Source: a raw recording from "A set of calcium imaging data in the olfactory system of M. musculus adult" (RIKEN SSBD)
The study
The authors use in vivo two-photon GCaMP imaging of sensory neurons, their axon terminals in glomeruli, and mitral/tufted cells, comparing activity during nasal airflow and during odors at several dilutions.

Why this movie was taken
It is one of many odor trials, filmed as a narrow, fast-scanned strip to follow single sniff cycles. The mouse is tracheotomized, with artificial sniffing, one cycle per 0.6 s (inferred). Mitral/tufted cells, probably their dendrites in glomeruli (inferred), express the calcium sensor GCaMP3. Odor and dilution are inferred from the label "Var100". Exposure lasts 12 s; its onset, about 55 s, is not recorded but estimated from other trials. Both panels show the same 211 x 32 µm strip, 0.66 µm per pixel. Top: fluorescence in gray. Bottom: dF/F against the 48-53 s mean, 4 µm blur: black no change, red, yellow, white increases (+30, +80, +150% or more), blue and cyan decreases (-25, -50%). Each of 273 frames averages 3 scans, 0.103 s apart, covering 48.0-75.9 s of an 81 s recording. No motion or bleaching correction; the uncorrected detector offset affects dF/F size.

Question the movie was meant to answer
Does mitral/tufted cell calcium change around the odor exposure, where in the strip, in which direction, and with what timing relative to odor and sniff cycles?

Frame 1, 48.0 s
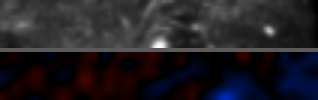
Mitral and tufted cells carry the olfactory bulb's output. Each typically sends one primary dendrite into a single glomerulus, where sensory axons expressing the same odorant receptor release glutamate. The resulting depolarization and firing admit calcium, which GCaMP3 reports as brighter fluorescence. Periglomerular and granule cells inhibit these neurons, so an odor can drive some glomeruli and suppress others. In other work from this field, sensory neurons also respond to airflow itself, so the artificial sniffs may pace the network before any odor arrives. The experiment tests how probable valeraldehyde, a five-carbon aldehyde, changes that activity. With about six frames per sniff, cycle-by-cycle modulation could be resolved, though GCaMP3's slow decay will smooth it.

The system is now in its pre-odor state, about 7 s before estimated onset. The strip shows diffuse labelled neuropil, fine strands that are probably dendrites, and a few compact bright structures, perhaps somata or thick processes cut in cross-section; glomerular borders are not clear. Calcium lies near its baseline mean, with weak, patchy deviations of both signs. The strongest, a local decrease in dim neuropil, could be a trough in ongoing or sniff-linked activity, but noise or slight tissue motion could equally produce it; one frame cannot decide.

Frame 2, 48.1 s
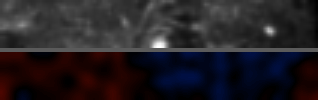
The mitral/tufted network remains in its pre-odor state, with no convincing calcium event over this tenth of a second. The local decrease singled out at 48.0 s has almost vanished, and the dim neuropil there has returned close to its mean. GCaMP3 reports calcium changes over roughly a hundred milliseconds or more, so such a rapid recovery favors noise or a small tissue shift over a real trough, though it doesn't exclude one.

Weak deviations have regrouped: neuropil across about half the strip sits slightly above baseline, while most of the other half sits slightly below. If dendrites in neighboring glomeruli differed in sniff phase, they could produce such a split, but that is a guess. It would have to return about every 0.6 s to count as airflow-driven activity. The compact bright structures and fine strands, probably somata and dendrites, keep their places and brightness, so no labelled element has clearly become active.

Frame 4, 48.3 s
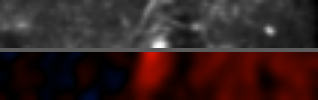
A calcium rise now appears in the fine strands, probably mitral/tufted dendrites, that run beside the brightest compact structure. It starts along the strands at 48.2 s and strengthens at 48.3 s to somewhat below +30%, and the strands themselves stand out more brightly. Because it builds over two frames while neighbouring landmarks hold position, noise or sideways movement is less likely, though a small focus shift remains possible. With odor still about 7 s away, airflow-driven sensory input to one glomerulus could be depolarizing these dendrites; spontaneous firing would look the same.

Neuropil on the side that was slightly below its mean also rises, more weakly, while the other side settles back to baseline. That reversal fits a sniff-phase difference but needs repeats at 0.6 s. The two brightest compact structures change little in dF/F, so they do not share the rise; they may belong to other cells or hold GCaMP3 that is already bright and poorly responsive.

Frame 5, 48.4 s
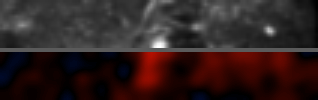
The calcium rise in the strands beside the brightest compact structure has stopped growing but persists, holding just below its 48.3 s level. These are probably mitral/tufted dendrites whose calcium entry has slowed while the calcium already inside still occupies GCaMP3. In other work this sensor takes several hundred milliseconds to decay, so a level signal need not mean continued firing. Persistence in the same strands over three frames makes random noise less likely, but a lingering focus shift would look similar.

Neuropil beyond the strands, on the side that rose at 48.3 s, stays weakly above its mean, while the opposite side remains mixed around baseline. The patches within each side reshuffle, and the dim far end slips back toward its mean; there the few photons make such changes indistinguishable from noise. If sniffs pace the strands, they should fall soon and peak again near 48.9 s; a lone transient would favor spontaneous activity.

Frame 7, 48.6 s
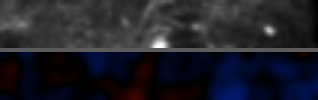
The calcium rise in the strands beside the brightest compact structure is ending, as probable mitral/tufted dendrites clear or buffer calcium faster than they admit it. The strands weaken by 48.5 s and keep only a faint trace above their mean at 48.6 s, so the whole transient has lasted about 0.4 s, short enough to fit within one 0.6 s sniff. This fall over about 0.2 s is quicker than the slow GCaMP3 decay I stressed at 48.4 s, which leaves a brief focus shift more plausible.

Neuropil beyond the strands falls sooner, nearing its mean at 48.5 s and dipping weakly below it at 48.6 s. That need not be inhibition: the baseline averages several sniffs, so a paced signal must spend part of each cycle below it. The compact structures stay in place, arguing against sideways drift. A repeat near 48.9 s remains the test for airflow pacing, although rhythmic tissue motion could also recur.

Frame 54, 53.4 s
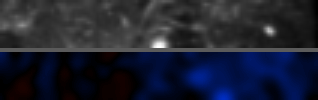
Mitral/tufted dendrites still show no lasting change, about 1.6 s before the estimated odor onset, but their calcium now clearly follows the sniffs. The strands beside the brightest compact structure rise again near 48.9 s, passing the test set at 48.6 s, and the cycle then repeats every 0.60 s. It swings about 6-7% either side of the mean in the strands and 4-5% in neuropil beyond them. This regularity strengthens airflow pacing over a lone spontaneous transient: each sniff may stimulate mechanosensitive sensory neurons, whose terminals then excite mitral/tufted dendrites. Sideways tissue movement at the sniff rhythm is negligible, under 0.02 µm, although sniff-locked focus movement is not excluded.

The low state now is therefore probably a trough rather than inhibition. The opposite half swings by only 1-2% and peaks nearly 0.2 s earlier in the cycle, so its glomeruli may receive weaker and differently timed airflow input, as guessed at 48.1 s. Any odor response must exceed this cycle.

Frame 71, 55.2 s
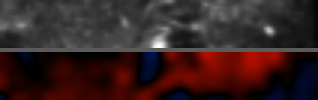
Mitral/tufted dendrites may now be starting their odor response. Calcium rises abruptly between 55.1 and 55.2 s, to about +15% and locally near +25% in neuropil between the two brightest compact structures, and to about +5% across much of the other half. Airflow pacing alone explains this poorly: this frame falls three 0.6 s cycles after the 53.4 s trough, and the same neuropil was also low at 54.7 s, rose weakly at 54.9 s and was back near its mean by 55.0-55.1 s. A rise in the expected trough, near the estimated 55 s onset, fits valeraldehyde-driven glutamate release from sensory axons. The strongest neuropil may belong to one or more better-tuned glomeruli.

One frame cannot establish this. The strands beside the brightest compact structure dip by about 4%, no deeper than their ordinary sniff troughs, so that decrease is not evidence of inhibition. The brightest compact structure changes outline as a process joined to it brightens, although slight movement could add to this. An odor response should persist or build over the coming sniffs; movement should reverse.

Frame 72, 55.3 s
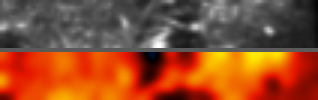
Mitral/tufted dendrites along most of the strip now admit calcium together, probably as sensory axons responding to valeraldehyde release glutamate in several glomeruli at once. Within 0.1 s, neuropil between the two brightest compact structures climbs from about +15% to about +60%, locally near +80%. The opposite half, barely raised at 55.2 s, reaches roughly +40 to +55%. This far exceeds the earlier sniff cycle, and the strands sharpen again while the signal grows, so movement is now a weak explanation for the main rise. The broad recruitment would suit a strong odor stimulus.

The response is not uniform: both bright compact structures (about +20%), the dark gaps around the strands and the dim far end rise least, which argues against a general change in light or detector gain. The compact structures may be bright, poorly responsive cells. The strands beside the brightest one have only just left their trough, at about +6%; they also peaked slightly after the neuropil in the pre-odor cycle, so their delay fits later recruitment rather than inhibition.

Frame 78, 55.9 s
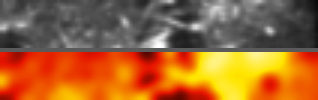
Mitral/tufted dendrites complete one odor-driven calcium cycle and begin another, so the response is now locked to sniffing. Calcium peaks at 55.4-55.5 s, above +100% and locally near +150% in neuropil between the two brightest compact structures, falls to a trough at 55.8 s, then rises again across most of the strip at 55.9 s. Peak and trough fall four 0.6 s cycles after those at 53.1 and 53.4 s. Each inhalation probably delivers valeraldehyde and a fresh burst of sensory glutamate, amplifying the airflow-paced rhythm.

The two sides differ in timing. The opposite half, after peaking around +65%, drops quickly to about +30%, less than half its peak, while the stronger neuropil still holds about +70%, roughly two thirds of its peak. Its dendrites may keep firing longer, or simply carry more calcium into the next sniff; inhibition could shorten the weaker response. Stable landmarks make movement an unlikely cause of this difference.

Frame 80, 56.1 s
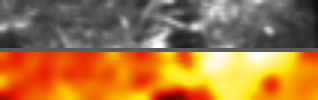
Mitral/tufted dendrites reach the peak of their second odor-driven calcium cycle, and the two halves again part ways. Calcium rises across most of the strip to 56.0 s, 0.6 s after the first peak began. By 56.1 s the weaker half is already slipping from about +45 to +60% toward +40%, while neuropil between the two brightest compact structures holds well above +100%, locally near +150%. Since this contrast now recurs within a sniff, it probably reflects glomerular differences rather than chance: better-tuned sensory axons may release glutamate for longer, or inhibition may cut the weaker response short.

The stronger neuropil matches or slightly exceeds its first peak, as expected if new entry adds to calcium left from the previous sniff. The weaker half looks slightly lower than at its first peak, perhaps from adaptation or inhibition, though two cycles cannot show a trend. The dark gap beside the brightest compact structure still barely rises, so the signal remains confined to labelled tissue.

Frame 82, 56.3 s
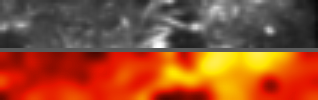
Mitral/tufted dendrites now enter the falling phase of their second odor cycle, clearing or buffering calcium faster than they admit it as the sniff's glutamate drive probably wanes. The weaker half declines steadily, from about +54% at its 56.0 s peak to about +28% at 56.3 s, and an oblique strand there, probably a dendrite, fades into the surrounding neuropil. Neuropil between the two brightest compact structures holds up better at 56.2 s, then drops from about +110% to about +70%, locally near +100%. The weaker half thus loses roughly half its peak and the stronger about a third, consistent with briefer input or stronger inhibition there.

The arching strands beside the brightest compact structure stay near +70%, down only about a fifth from their peak; those dendrites may fire longer or clear calcium more slowly. Landmarks hold position, so this is not sideways drift. The weaker half is already about as low as at its 55.8 s trough, which hints at adaptation or growing inhibition, but the second trough, expected near 56.4 s, is still to come.

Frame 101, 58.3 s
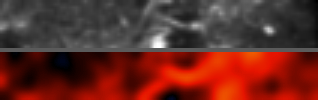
Mitral/tufted dendrites are adapting while the odor is probably still present: their responses stay locked to sniffing but sit on a falling floor. In the sniff just completed, calcium rises from a trough at 57.6 s to a peak at 57.8-57.9 s, then falls to another at about 58.2-58.3 s, keeping the rhythm of the first odor cycles. Neuropil between the two brightest compact structures now peaks near +70%, locally +105%, and falls to about +32%, whereas its first peak and trough were about +110% and +70%. Its swing within a sniff is thus still about 40 points. The weaker half moves only between about +24% and +10%, against a first swing of about 35 points.

In the strong neuropil, then, sustained excitation fades while the sniff-locked drive persists; in the weaker half both fade. Sensory adaptation, depressed glutamate release or growing inhibition could do this; bleaching alone would not remove so much so fast. The 56.1 s idea of calcium accumulating across sniffs does not hold beyond the first cycles. Isolated decreases are too small and brief to show suppression.

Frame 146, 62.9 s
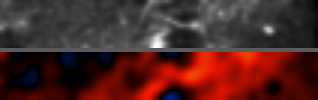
Mitral/tufted dendrites are still driven sniff by sniff, about 8 s into the estimated exposure, but adaptation has slowed. Neuropil between the two brightest compact structures climbs from about +18% at 62.4-62.5 s to about +48% at 62.7 s, locally +70%, most of it within 0.1 s, then is falling again by 62.9 s. Its peaks are about a third below those near 57.8 s and its swing has narrowed from about 40 to 30 points, so sniff-locked drive now wanes along with sustained excitation. The arching strands cycle in step between about +20% and +45%.

The weaker half still follows every sniff, but only between about +4% and +10%. Small decreases there persist through the cycle, so my 58.3 s description of them as brief no longer holds. Lateral inhibition could suppress those dendrites, but weaker sensory input is at least as likely: in other work, suppressed mitral/tufted calcium is nearly always accompanied by reduced glutamate input (PMC8059884). Bleaching or slow drift could contribute. The stronger decrease hugging the brightest compact structure probably reflects drift, since tissue has moved about 0.3 µm and this lies along a sharp brightness edge.

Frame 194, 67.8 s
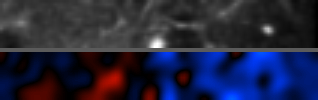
Mitral/tufted dendrites lose their odor response and fall below their pre-odor calcium level, probably because valeraldehyde has just ended, as the estimated 12 s exposure predicts. Until then adaptation had almost stopped: neuropil between the two brightest compact structures kept rising to about +43 to +49% with each sniff, the last time at 66.9 s. It then falls to about +9% at 67.2 s, crosses its mean by 67.4 s without the peak due near 67.5 s, and reaches about -15%, locally -25%, by 67.8 s, with an oblique process, probably a dendrite, emerging from the darkening background.

The missing peak suggests that both odor drive and the weaker airflow drive are reduced. Periglomerular or granule-cell inhibition outlasting the odor, afterhyperpolarization, or adapted sensory axons could each do this. Bleaching may lower the floor but cannot explain so rapid a fall.

The weaker half stays near baseline, but its oblique strand beside the brightest compact structure rises as the odor response ends, from about +14% at 67.2 s to +25% at 67.6 s, and stays near that level. Release from lateral inhibition could cause this, though a focus shift could too.

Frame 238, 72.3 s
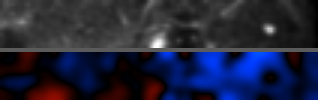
Mitral/tufted dendrites in the formerly strongest glomerular neuropil remain suppressed about 5 s after probable odor end. Between the two brightest compact structures, calcium stays about 15 to 20% below its pre-odor mean, locally 25%, so this is a sustained low state, not a trough. The far compact structure, about 10% low just after the odor, is back to about -3%, arguing against uniform bleaching or light loss. Tissue that had shifted about 0.3 µm sideways during the odor has mostly moved back while the neuropil stays low, which also weakens drift as the cause.

Airflow pacing is lost selectively. Strands beside the brightest compact structure still cycle every 0.6 s by about 4% either side, some two thirds of their pre-odor swing, and peak at the expected 71.7 s. The suppressed neuropil moves by only about 1%, against 4-5% before. Sniffs therefore still drive some dendrites, while these lose both their resting level and their rhythm, as expected if their own sensory axons remain adapted; lasting local inhibition is also possible, and either is likelier than afterhyperpolarization, which is usually briefer.

In the weaker half, the oblique strand's 67.8 s elevation is gone and its outline has changed, favoring a focus shift over release from lateral inhibition.

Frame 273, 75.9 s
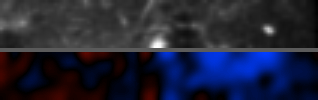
Mitral/tufted dendrites in the formerly strongest neuropil are still suppressed about 9 s after probable odor end. Calcium there moves between about 12 and 19% below its pre-odor mean, while the weaker half hovers around its mean. Across the strip the deepest losses follow the strongest excitation, which suits adapted sensory axons or inhibition recruited by the odor; bleaching should be more even, unless those dendrites bleach more.

The airflow rhythm is returning before the resting level does. From about 72 s the suppressed neuropil cycles again every 0.6 s, by some 2% either side, about half its pre-odor swing; the dim far end recovers to about 4%. Strands beside the brightest compact structure are raised at 75.3-75.4 s, fall by 75.6 s and rise again by 75.9 s, as expected. Sniff-driven input is therefore reaching these dendrites again, from a lower baseline.

The oblique process in the suppressed half has faded almost completely since 72.3 s, through slow calcium decay or a focus shift. The neuropil around it stayed equally low meanwhile, so that change does not account for the suppression. Full recovery lies beyond this record.

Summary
Mitral/tufted dendrites receive glutamate from sensory axons within glomeruli, and local interneurons inhibit them. GCaMP3 reports the resulting calcium. Before odor (48.0-55.1 s), calcium stayed near baseline with a weak but regular 0.60 s rhythm, about 4-7% either side of the mean in the strands and the later strongest neuropil, probably driven by airflow. At 55.2-55.3 s, dendrites along most of the strip admitted calcium together, as expected if valeraldehyde recruited several glomeruli. Neuropil between the two brightest compact structures reached about +110%, locally +150%, and the opposite half about +65%. Responses then followed every sniff. In the strong neuropil troughs fell first (about +70% to +32% by 58.3 s); its peaks settled near +45% from about 63 s to 66.9 s. The weaker half kept cycling, but only between about +3% and +12%. The response then stopped within about 0.5 s, and the formerly strongest neuropil fell about 15-20% below its pre-odor mean, losing most of its sniff rhythm. The rhythm partly returned after 72 s, but the level was still low at 75.9 s, suggesting sensory adaptation or lasting inhibition.

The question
The movie answers this well for the increase and reasonably for the later decrease. Calcium rises at 55.2-55.3 s and collapses between 66.9 and 67.4 s, matching the estimated 12 s exposure, although odor timing was not recorded. The rise is widespread but strongest between the two brightest compact structures, and locked to the 0.60 s sniff throughout. In the strong neuropil, airflow and odor cycles have nearly the same phase, whereas the weaker half peaks about 0.15 s later with odor than it did with airflow alone. The later decrease in the strong neuropil (67.4-75.9 s) is sustained. Three repeat trials of the same strip show the same onset rise, decline, drop below baseline and phase difference, so these reproduce; they also start from similar brightness, so the low state is not accumulated bleaching. Odor-locked focus movement is not excluded, and without a blank or another odor, specificity is untested.

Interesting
1. Dendrites adapt unevenly. The weaker half loses about four fifths of its sniff-locked swing by 62.9 s, the strongest neuropil only about a quarter. Weaker sensory input or lateral inhibition could explain this; in other work, suppressed mitral/tufted calcium usually accompanies reduced glutamate input (PMC8059884). I am confident of the difference, not its cause. Imaging sensory terminals in the same glomeruli, then blocking GABA receptors locally, would separate the two.

2. The deepest post-odor decrease follows the strongest excitation, and those dendrites lose their airflow rhythm while nearby strands keep theirs. This could be a local memory of recent odor that lowers responses to the next one; prolonged odor is known to habituate glomerular responses through reduced peripheral input (PMC4585128). My confidence is fairly high in the decrease, moderate in its neural origin. Blank trials, a calcium-insensitive reference dye and a second odor pulse during the low state would test it.

3. Odor seems to shift the weaker half later in the sniff cycle by about a quarter cycle, while the strong neuropil hardly shifts. Timing within a sniff could therefore carry odor information beyond response size. My confidence is moderate, because the airflow rhythm there is only 1-2%, although the shift recurs in all four trials. Averaging many sniffs per glomerulus at several dilutions would test it.

